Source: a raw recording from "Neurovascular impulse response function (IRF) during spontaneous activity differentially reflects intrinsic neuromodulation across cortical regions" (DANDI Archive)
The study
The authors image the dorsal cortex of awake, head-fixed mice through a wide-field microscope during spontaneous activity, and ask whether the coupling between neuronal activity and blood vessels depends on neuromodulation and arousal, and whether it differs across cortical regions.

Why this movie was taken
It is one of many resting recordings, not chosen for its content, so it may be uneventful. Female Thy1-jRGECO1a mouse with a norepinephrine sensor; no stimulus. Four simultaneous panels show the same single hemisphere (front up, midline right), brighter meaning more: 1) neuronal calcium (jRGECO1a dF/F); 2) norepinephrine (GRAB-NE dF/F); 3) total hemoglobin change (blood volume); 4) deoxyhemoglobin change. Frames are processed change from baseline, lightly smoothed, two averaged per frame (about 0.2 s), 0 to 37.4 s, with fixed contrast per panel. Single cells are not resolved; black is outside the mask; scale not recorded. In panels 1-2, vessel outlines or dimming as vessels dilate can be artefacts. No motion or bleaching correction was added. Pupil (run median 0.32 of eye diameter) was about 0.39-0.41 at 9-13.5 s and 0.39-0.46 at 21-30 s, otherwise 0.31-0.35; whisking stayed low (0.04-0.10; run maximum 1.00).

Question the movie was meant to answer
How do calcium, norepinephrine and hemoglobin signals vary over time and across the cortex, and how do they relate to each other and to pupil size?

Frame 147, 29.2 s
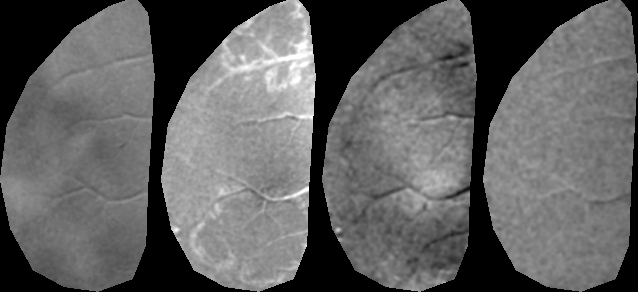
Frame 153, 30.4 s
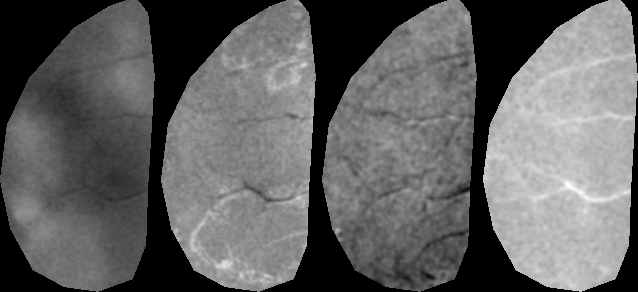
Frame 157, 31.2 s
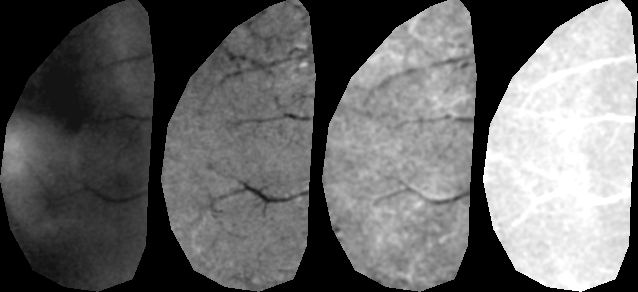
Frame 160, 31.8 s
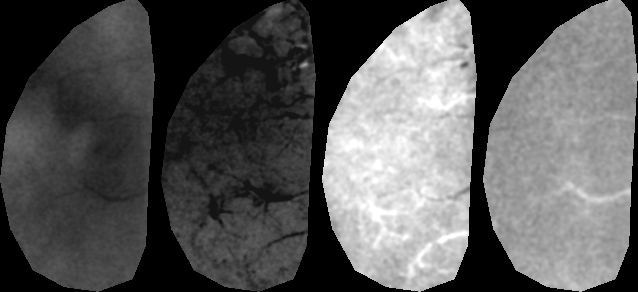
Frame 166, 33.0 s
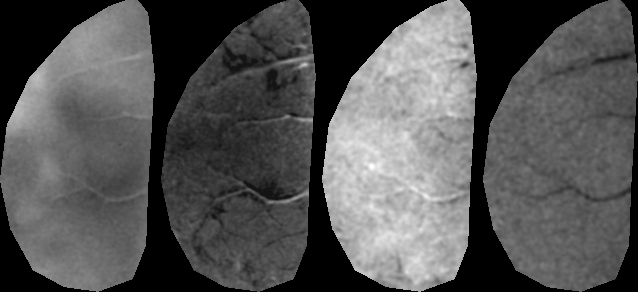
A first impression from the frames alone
Small burst site keeps extra blood for about 10 s, reversing its earlier depletion. Seen: after the 27.6 s burst, a small patch beside the posterior vein holds more blood than its surroundings at 28.8-29.2 s. A similar brighter spot recurs at 33.6, 34.4, 35.2 and 36.2 s, and at 37.4 s while nearby tissue empties. GRAB-NE has a matching dim spot at 33.0 and 35.2-36.4 s. Around 2-5 s this region was among the emptiest in the hemisphere. Established: functional hyperemia after a brief burst usually decays within several seconds. Inference: some local arterioles or capillaries may stay dilated through a slow mediator (astrocytic, nitric oxide or metabolic), or repeated weak calcium foci may re-trigger them. The patch is visibly faint around 30.4 s, so it may be repeated rather than continuous.

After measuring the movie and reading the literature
Active cortex patch stays slightly blood-rich, with gaps
After eight seconds of repeated neuronal bursts in one clip, a small patch of mouse cortex beside a vein held slightly more blood than its surroundings in 28 of 41 later frames, but the surplus nearly vanished in between, similar bursts elsewhere left no such tail, and drift at the vein could explain part of it.

What could not be tested comes first: raw frames could not be registered, and no other movie shows this hemisphere, so this is one site in one clip.

The patch beside the posterior vein is there. Relative to a ring that leaves out the vein, total hemoglobin was +0.66 uM at 28.4-29.4 s and +0.18, +0.24 and +0.29 uM in the windows from 33.2 s to the end. It exceeded 0.1 uM in 28 of 41 frames after 29.4 s, against 29 of 100 before 20 s.

Three parts of the description need changing. The surplus is not continuous: it was +0.02 uM at 30.2 s and +0.01 at 32.6 s before rising to +0.35 at 37.0 s. The early depletion was mainly regional, and the small local deficit vanishes after vein-edge regression. And the site had been active repeatedly from about 20 to 28 s, not once.

Much of it looks like ordinary coupling. The blood surplus follows the calcium surplus by 1.2 s, and local calcium was again positive at 33.2-36.5 s, about when the surplus regrew. A fast kernel alone fails on held-out data (R2 -0.39); a slow calcium kernel or a plain ramp repairs it about equally (0.42, 0.47). With the slow kernel no post-burst step is needed (-0.07 +/- 0.05).

Several results count against a biological tail. The strongest unexplained late blood signal lies on or beside the vein, and 22 of 649 sites matched the patch. Once four vein-edge components are removed, 33.2-35 s (+0.17) is hardly above 14-20 s (+0.14), though the last 2.4 s still stands out. Only 1 of 57 isolated bursts in six movies kept more than 0.1 uM at 6-10 s, none of 12 here; that test subtracts each site's median, so it is conservative. One other recording, of the other hemisphere, shows a surplus fading over about 25 s.

The dim norepinephrine spot is not independent support: it mirrors the blood signal at the same moment (r=-0.83), and hemoglobin absorbs this sensor's light. A real local change is not excluded.

Averaging and smoothing could not make the patch, but an excerpt with a baseline set elsewhere and no motion correction could make drift look like retention.

The readable record does not describe this; the paper was not found. The nearest paper opened concerns nitric-oxide neurons and sustained blood volume; no mediator is identified here. I score it low: local hyperemia with an unresolved slow remainder.

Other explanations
1. Slow drift, vein or tissue shift, or focus change (about 30% as main cause). For: a ramp does as well as a slow vascular tail; the strongest unexplained late HbT lies on or beside the vein, and four vein-edge components explain 60% of the excess; the GRAB-NE vein-edge dipole went from -0.01 at 14-20 s to -1.29 at 35-36.5 s, and the excess correlates with the HbT and NE dipoles (r=0.57, -0.59); long local HbT offsets without a matching burst occur in rec_16124022 and rec_16124013. Against: +0.24 and +0.40 uM remain after 35 s with vein components removed; fast motion explains only 10% of fast variance; the excess follows calcium by 1.2 s.

2. Genuine local vascular memory of about 10 s, by a slow mediator such as astrocytes or nitric oxide (about 8%). For: the fast model fails held out; rec_16124023 holds 0.3-0.5 uM through 18 s, then fades. Against: near zero at 30.2 and 32.6 s; 1 of 57 isolated bursts kept a tail, 0 of 12 in this movie; the anterior burst site fell from +0.37 to +0.01, -0.19 and -0.09 by 35 s, rising (+0.12, +0.28) only when its calcium rose again.

3. Local norepinephrine dip letting vessels dilate. For: GRAB-NE is dim there. Against: it mirrors HbT at zero lag, as does the global signal (r=-0.81, slope -1.58 %/uM), so residual hemoglobin absorption would suffice. True vasoconstriction would also give the global relation; open.

4. Larger gain of the patch to global blood swings. Patch-on-ring slope 1.17-1.19 leaves +0.34 to +0.40 at 27.6-29.4 s and +0.21 to +0.25 after 36.5 s, but little at 33-36.5 s (-0.10 to +0.06). So gain can absorb much of the 31-36.5 s excess, not the end.

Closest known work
Nearest opened: PMC12604857 (passages read): type-I nNOS neurons support the sustained blood-volume response to long whisker stimulation and the post-stimulus undershoot. Same: slow component of blood volume related to activity, resting and evoked. Differs: evoked responses; brief stimuli end in an undershoot, not a prolonged excess. Left as new: only one patch in one clip with an intermittent 0.1-0.3 uM surplus after spontaneous bursts.

Dandiset 001211 record (opened): same data; hemodynamics predicted from calcium and NE; no site-specific tail in the text.

PMC4922613 (passages read): awake mouse hemodynamics split into local and global pupil-linked parts. Differs: stimulus-driven visual cortex; no post-burst persistence in the passages read.

PMC13624313 (passages read): 20 s but not 5 s stimulation engages an astrocytic blood-volume pathway. Differs: urethane anaesthesia, forepaw stimulus. A lead only.

PMC11177117 (passages read): similar widefield system; states that hemoglobin absorbs in blue-green light and modulates fluorescence.

PMC12119086 (search abstract only; not opened): hemodynamic occlusion contaminates fluorescence imaging.

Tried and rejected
Vein contamination as the whole cause: not supported by buffers of 10 and 14 px, but not excluded as a part. Frame-to-frame vein motion: weak, 10% of fast variance. Repeated frames: none. HbT display saturation: 0.15% of pixels high, 0.3% low. Patch calcium clips in six frames, so calcium is underestimated. General slow tail: pooled lagged fits gave 0.03-0.05 uM per % at 6-12 s here, mostly 0-0.02 elsewhere with exceptions (0.04 at 6-8 s in rec_16124022, -0.03 at 10-12 s in rec_16124013); 1 of 57 isolated bursts.

Processing: two raw frames averaged per frame and 1-1.5 px smoothing cannot create a 10 s local surplus. The clip is an excerpt from a 6000-frame run with a baseline set elsewhere, so its zero is arbitrary here and a slow trend over 37 s could look like retention. No motion correction was added.

Not done: registration, raw reflectance, other runs of this hemisphere, two-photon.

